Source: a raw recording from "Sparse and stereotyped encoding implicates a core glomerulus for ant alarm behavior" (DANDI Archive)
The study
The authors image the antennal lobe, the brain's first smell centre, in living clonal raider ants (Ooceraea biroi) to ask how alarm pheromones are represented across its glomeruli and how alike this is between individuals. Odours are alarm pheromones, general odorants or paraffin oil (control).

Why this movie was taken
It is one recording of many, from the unilateral alarm pheromone experiment, and was not chosen for what it shows. A worker 92-99 days into adulthood expresses GCaMP6s in olfactory sensory neurons (ObirOrco-QF2, 15xQUAS-GCaMP6s; the line also carries ie1-DsRed); their axons end in the glomeruli and brighten as calcium rises. 4-methyl-3-heptanone (48%) is given from 2.3 to 7.3 s. Two-photon, right lobe, 40 volumes about 1.2 s apart, 0 to 47.18 s; 0.385 µm per pixel. Up is lateral and right anterior, but the picture may be rotated or mirrored. Left: fluorescence, maximum projection of 8 planes (35-140 µm deep), so depth is lost. Right: largest dF/F among planes against the first two volumes, black 0% or less, white +187%; falls are hidden. Sideways shifts are corrected; depth drift or tissue movement can cause speckle, patches or bright edges.

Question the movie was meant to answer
Does fluorescence in the antennal lobe change around the odour, and if so where, when and for how long?

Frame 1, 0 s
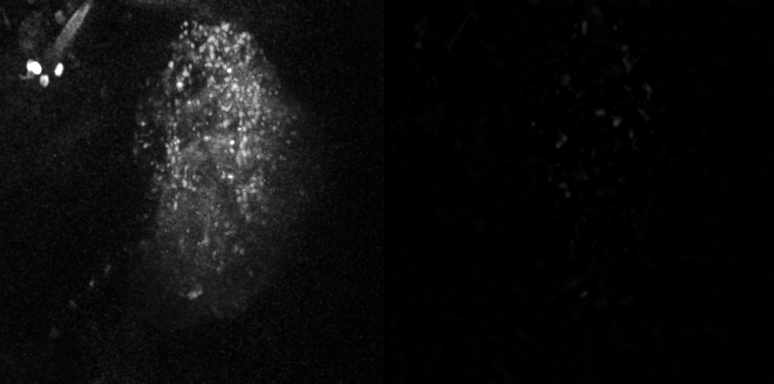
Olfactory sensory neurons in this worker's antenna send their axons into the antennal lobe, the elongated structure that carries most of the fluorescence. From other work, each such neuron generally expresses one odorant receptor together with the co-receptor Orco, and neurons sharing a receptor converge on the same glomerulus. Clonal raider ants have roughly 500 glomeruli, so an odour is encoded by which of them become active. Odour opens receptor-Orco channels in the antenna, spikes travel down the axons, and calcium enters their terminals, where GCaMP6s brightens. The signal therefore reports sensory input, not the output of projection neurons. The experiment asks which inputs 4-methyl-3-heptanone, an alarm pheromone, recruits.

The odour is still 2.3 s away, and the lobe is at rest. Resting GCaMP6s already outlines the axons and terminals as dense puncta, strongest toward the lateral end and dimmer toward the medial end, perhaps because of labelling density or depth. The few intense bodies outside the lobe are probably not glomeruli; they may be cells carrying the ie1-DsRed marker or autofluorescent tissue. The dF/F map is almost empty, as expected because this volume helps define the baseline. Its faint scattered flecks fill no glomerulus-sized area and probably reflect noise or slight movement, although small spontaneous activity cannot be excluded.

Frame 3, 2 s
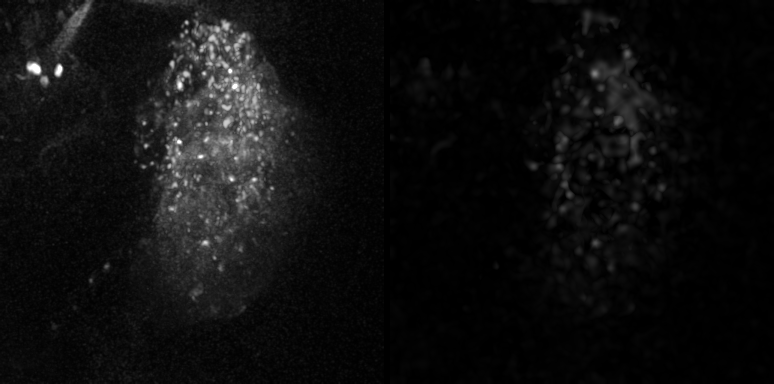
The lobe has mostly shifted within its imaged depth, and its sensory axons give no clear odour response yet. This volume falls right around valve opening at 2.3 s, so the pheromone has had little or no time to reach the antenna, open receptor-Orco channels and raise calcium in the terminals. The resting puncta have rearranged throughout the lobe, the intense bodies outside it have partly dimmed and a faint thread has appeared beside them. Odour-driven calcium would not be expected to change structures outside the lobe, so brain movement is the likelier cause; in the dF/F map it would leave the widespread small spots and dark-edged outlines now seen.

One broader, smoother patch in the lateral, anterior part of the lobe is harder to dismiss. It was already faintly present at 1 s, before the odour, and is now somewhat stronger. It could be spontaneous sensory activity, more movement, or the very start of a response; persistence and growth during the odour would favour a response.

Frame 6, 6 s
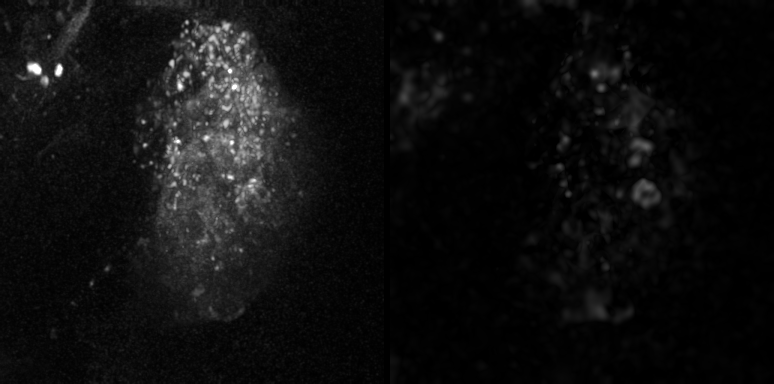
A small set of sensory axon terminals is now taking up calcium, probably the first response to the alarm pheromone. Midway along the lobe, on its anterior side, a rounded, glomerulus-sized ring is absent at 4 s, faint at 5 s and clear at 6 s, and a smaller curved pair just lateral to it sharpens with it. The delay after valve opening probably combines odour travel, the GCaMP6s rise and the slow volume rate. The ring shape fits a glomerulus seen in section: in honeybees, receptor axons end mainly in the glomerular rim. Most of the lobe stays dark, so recruitment looks sparse, although one trial cannot prove that the odour caused it.

The broad lateral, anterior patch persists but has faded by 6 s, which weakens the case for an odour response there. Widespread speckle has eased, as if the tissue partly settled. The new medial-edge patch and the haze outside the lobe may still be movement.

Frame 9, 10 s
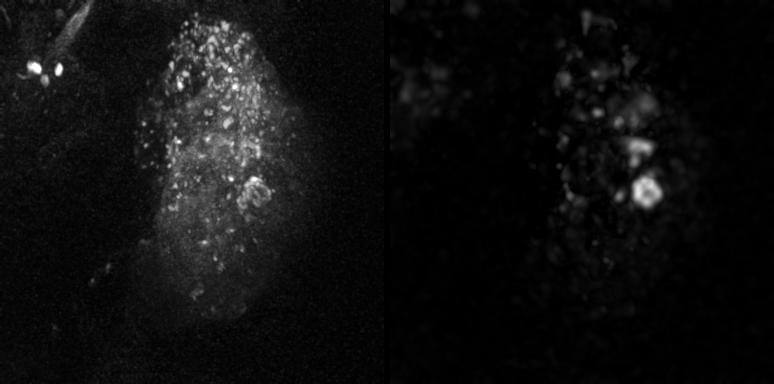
The same few groups of sensory axon terminals keep loading calcium, and the response is still growing at 10 s, about 2.4 s after the valve closed. The ring brightens at each step and now stands out in the raw fluorescence as a rim of terminals around a dimmer core, about 11 µm across, as expected of a single glomerulus. The curved pair lateral to it rises mostly by 8 s, then nearly levels off, and a small spot on the ring's posterior side strengthens too.

Slow GCaMP6s decay could hold a signal up, but a continued rise suggests ongoing receptor drive. The first signal lagged valve opening by over 2 s, so the pheromone probably also leaves the antenna late; lingering vapour is another possibility.

The medial-edge patch has vanished, supporting movement there. The broad lateral, anterior patch has risen back to at least its level around valve opening, so its cause stays open. New small spots at the lateral end coincide with shifting puncta and may be movement. Most of the lobe stays dark, so recruitment still looks sparse.

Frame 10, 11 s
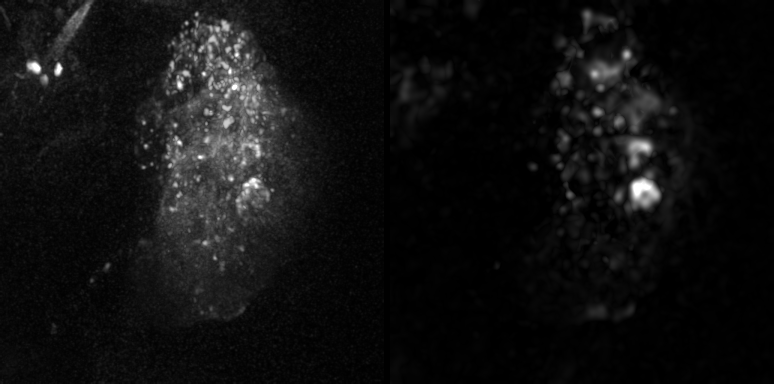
The sensory axons of the ring-shaped glomerulus still hold raised calcium nearly 4 s after the valve closed, but the tissue seems to have shifted again, so this step cannot be read as calcium alone. The ring's lateral and posterior rim brightens sharply and its core partly fills, while the raw ring turns from an even outline into a lopsided cluster. Further calcium entry could contribute, but a depth shift that images another section of the same glomerulus would also do this. The curved pair gains about a sixth, so it had not fully levelled off, unless the shift alone lifts it.

A crescent-shaped patch and a spot near the lateral end jump up within this one volume, the crescent about threefold. Late-recruited terminals could explain them, but speckle spreads across the lobe and the medial-edge patch returns at the same moment, which favours movement. Persistence after the tissue settles would argue for a real response. The broad lateral, anterior patch also brightens modestly in the same step, as movement would make it do.

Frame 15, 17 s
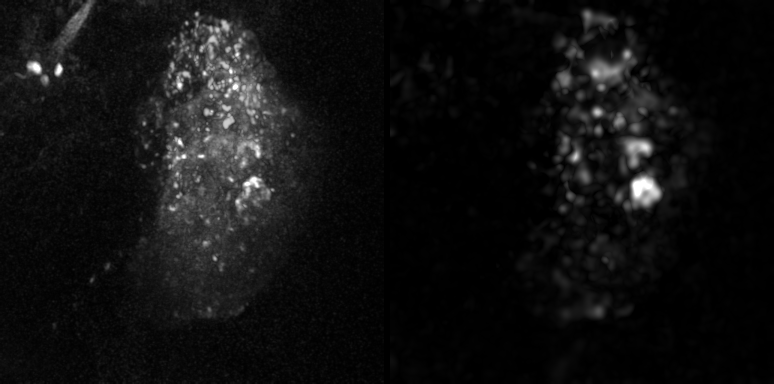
The ring-shaped glomerulus's sensory terminals hold their calcium high nearly 10 s after the valve closed, with no clear decay. The rim stays intense in every volume and fills in a little further by 16 s, while the raw cluster remains bright. Up to a quarter of the ring is at the map's white limit, so a further rise could be partly hidden. The curved pair also stays high, ending slightly above its level at 11 s. GCaMP6s usually decays within seconds after activity stops, so a hold this long probably means continued receptor drive, from lingering vapour or pheromone slowly leaving the antenna, or slow calcium clearance.

The medial-edge patch comes and goes between volumes, so the tissue is still moving. The ring and pair survive those shifts, which strengthens the case for a real response. The lateral crescent persists but dims and recovers, so it stays unresolved. The broad lateral, anterior patch neither fades nor grows clearly, so it still cannot be told from movement. The extra flecks on the posterior side at 17 s look like movement.

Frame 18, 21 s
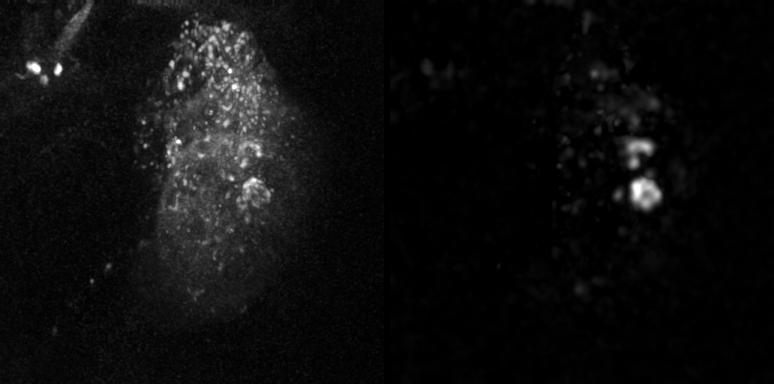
The sensory terminals of the ring-shaped glomerulus and the curved pair still hold raised calcium at 21 s, over 13 s after the valve closed, and they now stand almost alone. The tissue seems to have returned close to its baseline depth: the speckle eases at 18 s, returns at 19 s and nearly vanishes by 21 s, and the medial-edge patch goes with it. Calcium in so many unrelated terminals would hardly fall together within one volume, so movement explains most of those spots.

The lateral crescent collapses in the same step, so it was probably largely movement too. The ring regains its even rim and dimmer core in both views, suggesting that its lopsided form since 11 s mainly reflected a shifted section. Its rim looks slightly less intense, but early calcium decay cannot be separated from that shift. The spot on its posterior side also survives, so it may belong to the response. The broad lateral, anterior patch is only faint.

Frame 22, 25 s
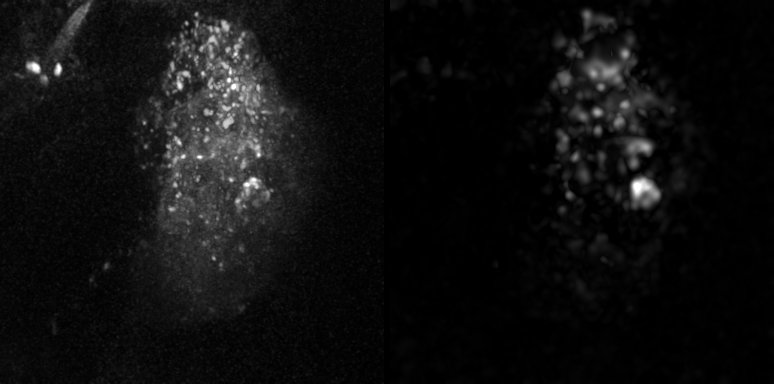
The ring-shaped glomerulus's sensory terminals still hold raised calcium at 25 s, about 18 s after the valve closed, but the signal has begun to fall slowly. From 21 to 24 s the section hardly changes, yet the ring loses about a sixth of its rise and the curved pair about a fifth, in rim and core alike. With the tissue this steady, early calcium clearance is the likeliest cause. The fall is far slower than GCaMP6s itself, so waning receptor drive or slow clearance probably sets its pace.

The tissue then probably shifts in depth again. Small spots build up from 23 s, and between 24 and 25 s speckle floods the lateral half of the lobe, the raw puncta rearrange and the intense bodies outside dim slightly. The lateral crescent returns in that same step, which strengthens the case that it is movement rather than late-recruited terminals. The ring turns lopsided again, brightest on its lateral, posterior side, much as after 11 s. The pair's medial member and the ring's posterior spot are hard to pick out among the speckle. The broad lateral, anterior patch brightens by more than half in that step too, so it now behaves like movement.

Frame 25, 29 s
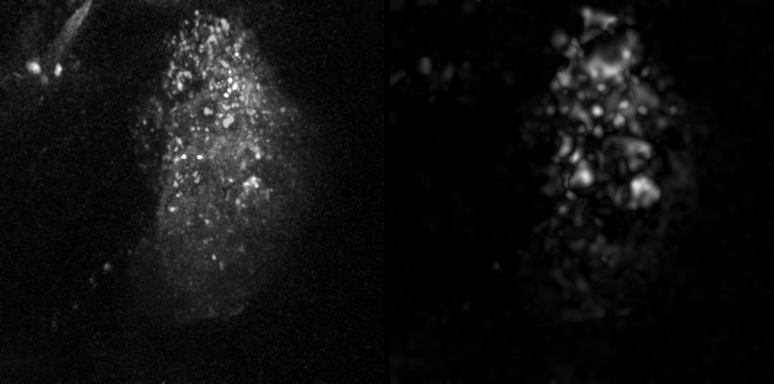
The ring-shaped glomerulus's sensory terminals still hold raised calcium at 29 s, nearly 22 s after the valve closed, but their signal keeps falling. The rim is steady from 25 to 27 s, then the ring loses about a quarter of its rise by 29 s as the raw cluster also dims. Slow calcium clearance or waning receptor drive would continue the fall seen before 25 s, but the tissue shifts in these volumes, so a changed section could add to it. The curved pair shows no matching clear decline; its outline broadens toward the posterior side by 29 s.

A large patch on the posterior side, opposite the ring, jumps up between 27 and 28 s and stays. A newly recruited glomerulus is possible, but nothing comparably bright appears there in the raw fluorescence, and dark-edged outlines spread around it while speckle and the lateral crescent strengthen, so movement is likelier. Its fate when the tissue settles will test this.

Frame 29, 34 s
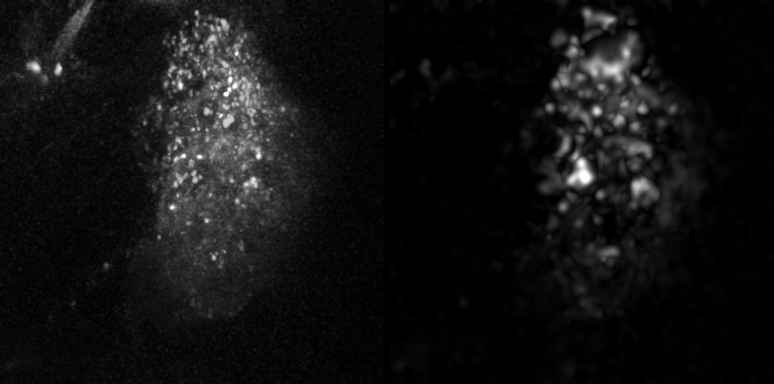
The sensory terminals of the ring-shaped glomerulus go on losing calcium signal, more than 26 s after the valve closed. The ring fades gradually by about a fifth from 29 to 34 s, which takes it below half of its level at 13 to 16 s. The pattern of spots around it hardly changes from 29 to 33 s, so a shifted section explains this less well than before, and waning receptor drive with calcium extrusion becomes likelier. The curved pair shows no clear net fall, but speckle overlaps it and its medial member has lost its compact shape. Both groups are still well above baseline, so recovery is slow and incomplete.

The posterior patch behaves differently: it strengthens at 30 s, eases by 33 s, then leaps at 34 s, with part of it at the map's white limit. Raw puncta now do cluster there, so a late-recruited glomerulus cannot be excluded. In the same volume, though, a medial spot appears, raw puncta rearrange and the intense bodies outside dim slightly, which points to another depth shift. The lateral crescent stays bright, consistent with tissue still displaced from its baseline depth.

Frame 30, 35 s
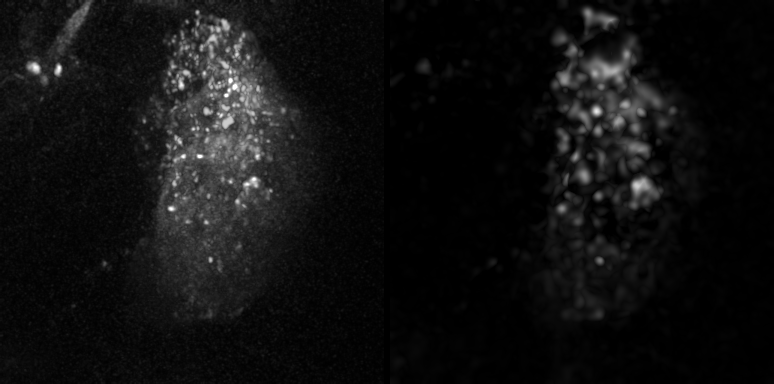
The sensory terminals of the ring-shaped glomerulus still hold raised calcium at 35 s, nearly 28 s after the valve closed, and their slow decline does not continue in this step. The cluster stays bright in the raw fluorescence and fills in slightly in the dF/F map, a change small enough to come from a shifted section. Calcium clearance is therefore still only probable. The curved pair is similar or slightly weaker.

The posterior patch collapses within this one volume, from near the map's white limit to a dim, smaller spot, and the raw puncta that clustered there at 34 s largely disappear. GCaMP6s would not be expected to release calcium that fast after a strong response, and the medial spot that appeared with the patch fades in the same step. Its brief peak was therefore most likely tissue passing through the imaged depth, not a late-recruited glomerulus. The lateral crescent persists, only a little dimmer, so the tissue has probably not returned to its baseline depth.

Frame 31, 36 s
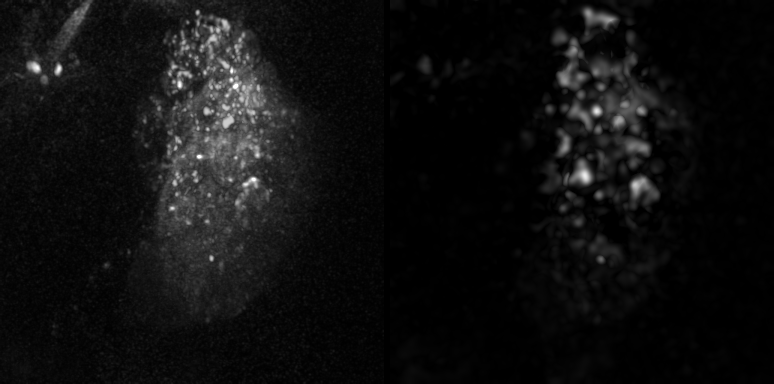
The ring-shaped glomerulus's sensory terminals still hold raised calcium at 36 s, nearly 29 s after the valve closed, and the tissue around them has shifted again. The cluster opens into an arch, bright on its lateral rim with a dimmer core, in both views. That is partway back to the even ring seen at 21 s, so it fits a section nearer the baseline depth. Its peak intensity is similar, so this step adds no evidence of calcium clearance, and the curved pair shows no clear change.

The lateral crescent collapses within this one volume, and the faint medial-edge patch goes with it, just as both did by 21 s. That repeat makes movement the most likely cause of both. The return is only partial, because many small spots remain across the lateral half. The posterior patch brightens again after its collapse at 35 s, without a matching bright cluster in the raw fluorescence. Such flickering between volumes suits tissue moving through the imaged depth better than slow GCaMP6s signals from a recruited glomerulus.

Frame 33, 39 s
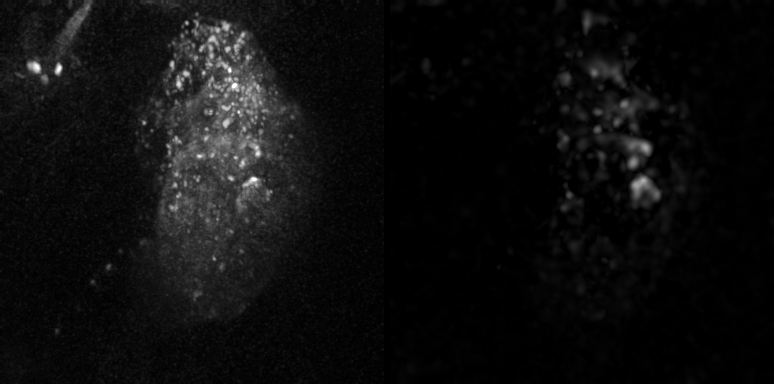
The sensory terminals of the ring-shaped glomerulus and the curved pair still hold raised calcium at 39 s, over 31 s after the valve closed, and again stand out as they did at 21 s. Changes before then are small, apart from the patches that flicker with movement. Then, between 38 and 39 s, the posterior patch vanishes and most of the speckle drops within one volume, while raw puncta rearrange, so the tissue has probably moved back near its baseline depth. That settles the posterior patch as almost certainly movement, since terminals that had truly loaded calcium would not all empty at once.

The ring keeps its arch and dimmer core. Its rise is now about half of that at 21 s, when the tissue lay in a similar section, so slow loss of calcium is the best reading. The curved pair has fallen less, by about a quarter; its medial member is compact again and its lateral member trails a faint band posteriorly that may be a neighbouring section.

The patch near the lateral end and the medial-edge patch both brighten at 38 s and fall at 39 s, again suggesting movement.

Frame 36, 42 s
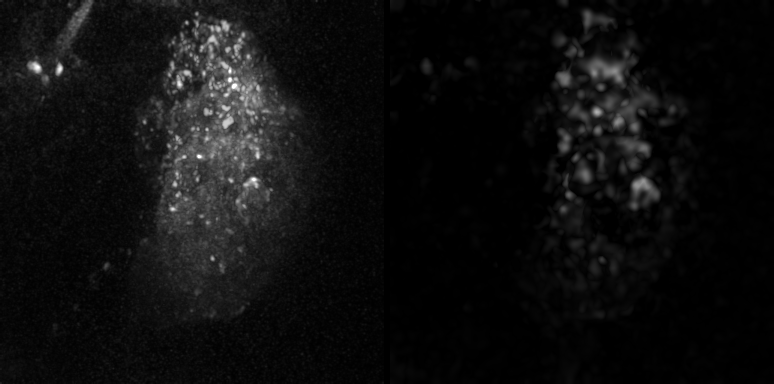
The ring-shaped glomerulus's sensory terminals still hold raised calcium at 42 s, 35 s after the valve closed, and at most they are clearing it slowly. The ring keeps its arch and dimmer core in every volume; it edges up slightly until 41 s, then drops by about a fifth at 42 s. Since calcium is unlikely to rebound and fall that way this late, much of this is probably a changed section. The curved pair weakens more: its medial member dims sharply at 40 s and stays dim, while the lateral member falls unevenly, by about a quarter overall. Calcium extrusion after receptor drive wanes would do this, but the tissue is shifting again, so a changed section could too.

Speckle and the patch near the lateral end rise at 40 s, ease at 41 s and rise again at 42 s, and a spot on the posterior side, opposite the ring, rises and falls with them. The medial-edge patch is clearest at 40 s. Such shared alternation between volumes is unlikely to be independent odour input to many glomeruli. It fits tissue moving in and out of its baseline depth, so recruitment still looks sparse.

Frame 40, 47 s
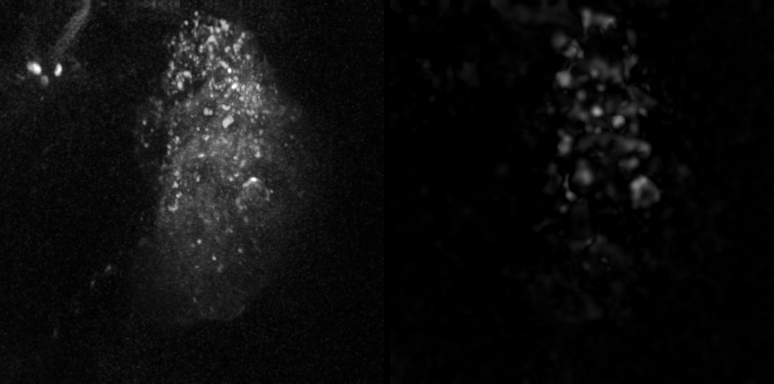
The sensory terminals of the ring-shaped glomerulus still hold some calcium as the recording ends at 47 s, nearly 40 s after the valve closed, so recovery is slow and incomplete. The ring loses about a sixth of its rise from 42 to 46 s. At 47 s its core darkens as speckle drops, probably because the section has moved partly back toward that of 21 s, but the rim stays brightest on its lateral, posterior side. The ring's rise is now under a third of that at 21 s and about a quarter of its peak, and the curved pair has fallen to a similar degree, which supports gradual calcium clearance. The pair's medial member becomes a compact spot again, so its earlier dimming was at least partly a changed section.

The lateral patch dims at 44 s, returns and dims again at 47 s, while the posterior spot peaks only at 46 s, as expected of movement. Spots remaining across the lateral half suggest incomplete realignment, which may also contribute to the residual signal. Overall, the pheromone probably recruited the ring glomerulus and a small neighbouring group. A repeat recording of the same odour in this ant brightens the same two places from 6 s, which makes the link to the odour firm, although a paraffin oil control has not been compared.

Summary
Odour opens receptor-Orco channels on antennal sensory neurons, and their spikes bring calcium into axon terminals in antennal-lobe glomeruli, where GCaMP6s reports the input. The lobe was at rest at 0 s. Movement at 2 s rearranged the puncta around valve opening (2.3 s) without a clear response. Terminals of one ring-shaped, glomerulus-sized structure about 11 µm across, midway along the lobe's anterior side, brightened faintly at 5 s and clearly at 6 s, with a curved pair just lateral to it. Both kept rising after the valve closed at 7.3 s, were highest from about 12 to 17 s, and stood almost alone at 21 s. The ring's signal was already falling from 21 to 24 s while the tissue was steady, reached about half of its peak by 30 s and about a quarter at 47 s, perhaps because receptor drive lingered or calcium cleared slowly. Other patches, such as the lateral crescent and the posterior patch at 34 and 36 s, came and went with tissue shifts and were probably mostly movement.

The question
Yes, in a small part of the lobe. Fluorescence rises after odour onset in the ring-shaped glomerulus and the adjoining curved pair: absent at 4 s, clear at 6 s, highest from about 12 to 17 s, best isolated at 21 s and incompletely recovered at 47 s. The ring is also visible in the raw fluorescence, for example as a cluster at 11 s, and survives repeated shifts. A second recording of the same odour in this ant shows the same ring and pair rising from 6 s, with less movement, so a calcium response to the odour is very likely. Such sparse input fits other work, in which 4-methyl-3-heptanone activated a median of two of about 500 glomeruli in two-month-old workers (PMC11265976). Exact amplitude and decay are uncertain, because the ring's peak partly exceeds the map's range, depth movement changes the section, and incomplete realignment may add to the late signal. Weak or inhibited glomeruli could be missed, since falls are hidden. No paraffin oil control was available to compare.

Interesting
1. The ring's signal outlasts the valve's closing by nearly 40 s. This could mean persistent pheromone, prolonged receptor firing or slow calcium clearance, possibly supporting lasting alarm. Persistence is fairly sure: in the repeat the ring took until about 28 s to fall to half its peak, and in another ant given the same dose a similarly placed glomerulus took until about 33 s. The cause is not known. Measuring vapour with a photoionisation detector, recording from the antenna, and comparing concentrations and paraffin oil would separate these.

2. The ring has a bright rim and dimmer core at 21 and 47 s, and again in the repeat. Sensory terminals may concentrate in the glomerular rim, as in honeybees. I am moderately sure, because shifts alter its shape. High-resolution volumes with co-stained synapses and projection neurons would test it.

3. The curved pair may belong to a different glomerulus from the ring, with a different receptor. In this ant, 12% 6-methyl-5-hepten-2-one brightens a ring-shaped area over the pair's position and leaves the alarm ring's position dark. The pair also peaks later than the ring in the repeat, though here it nears its peak slightly sooner, so their relative timing is not settled. I am moderately sure of the separate identity, because depth may differ between recordings and that response fluctuates with movement. Motion-corrected 3D imaging of both odours in one session, with anatomical segmentation, would test it.

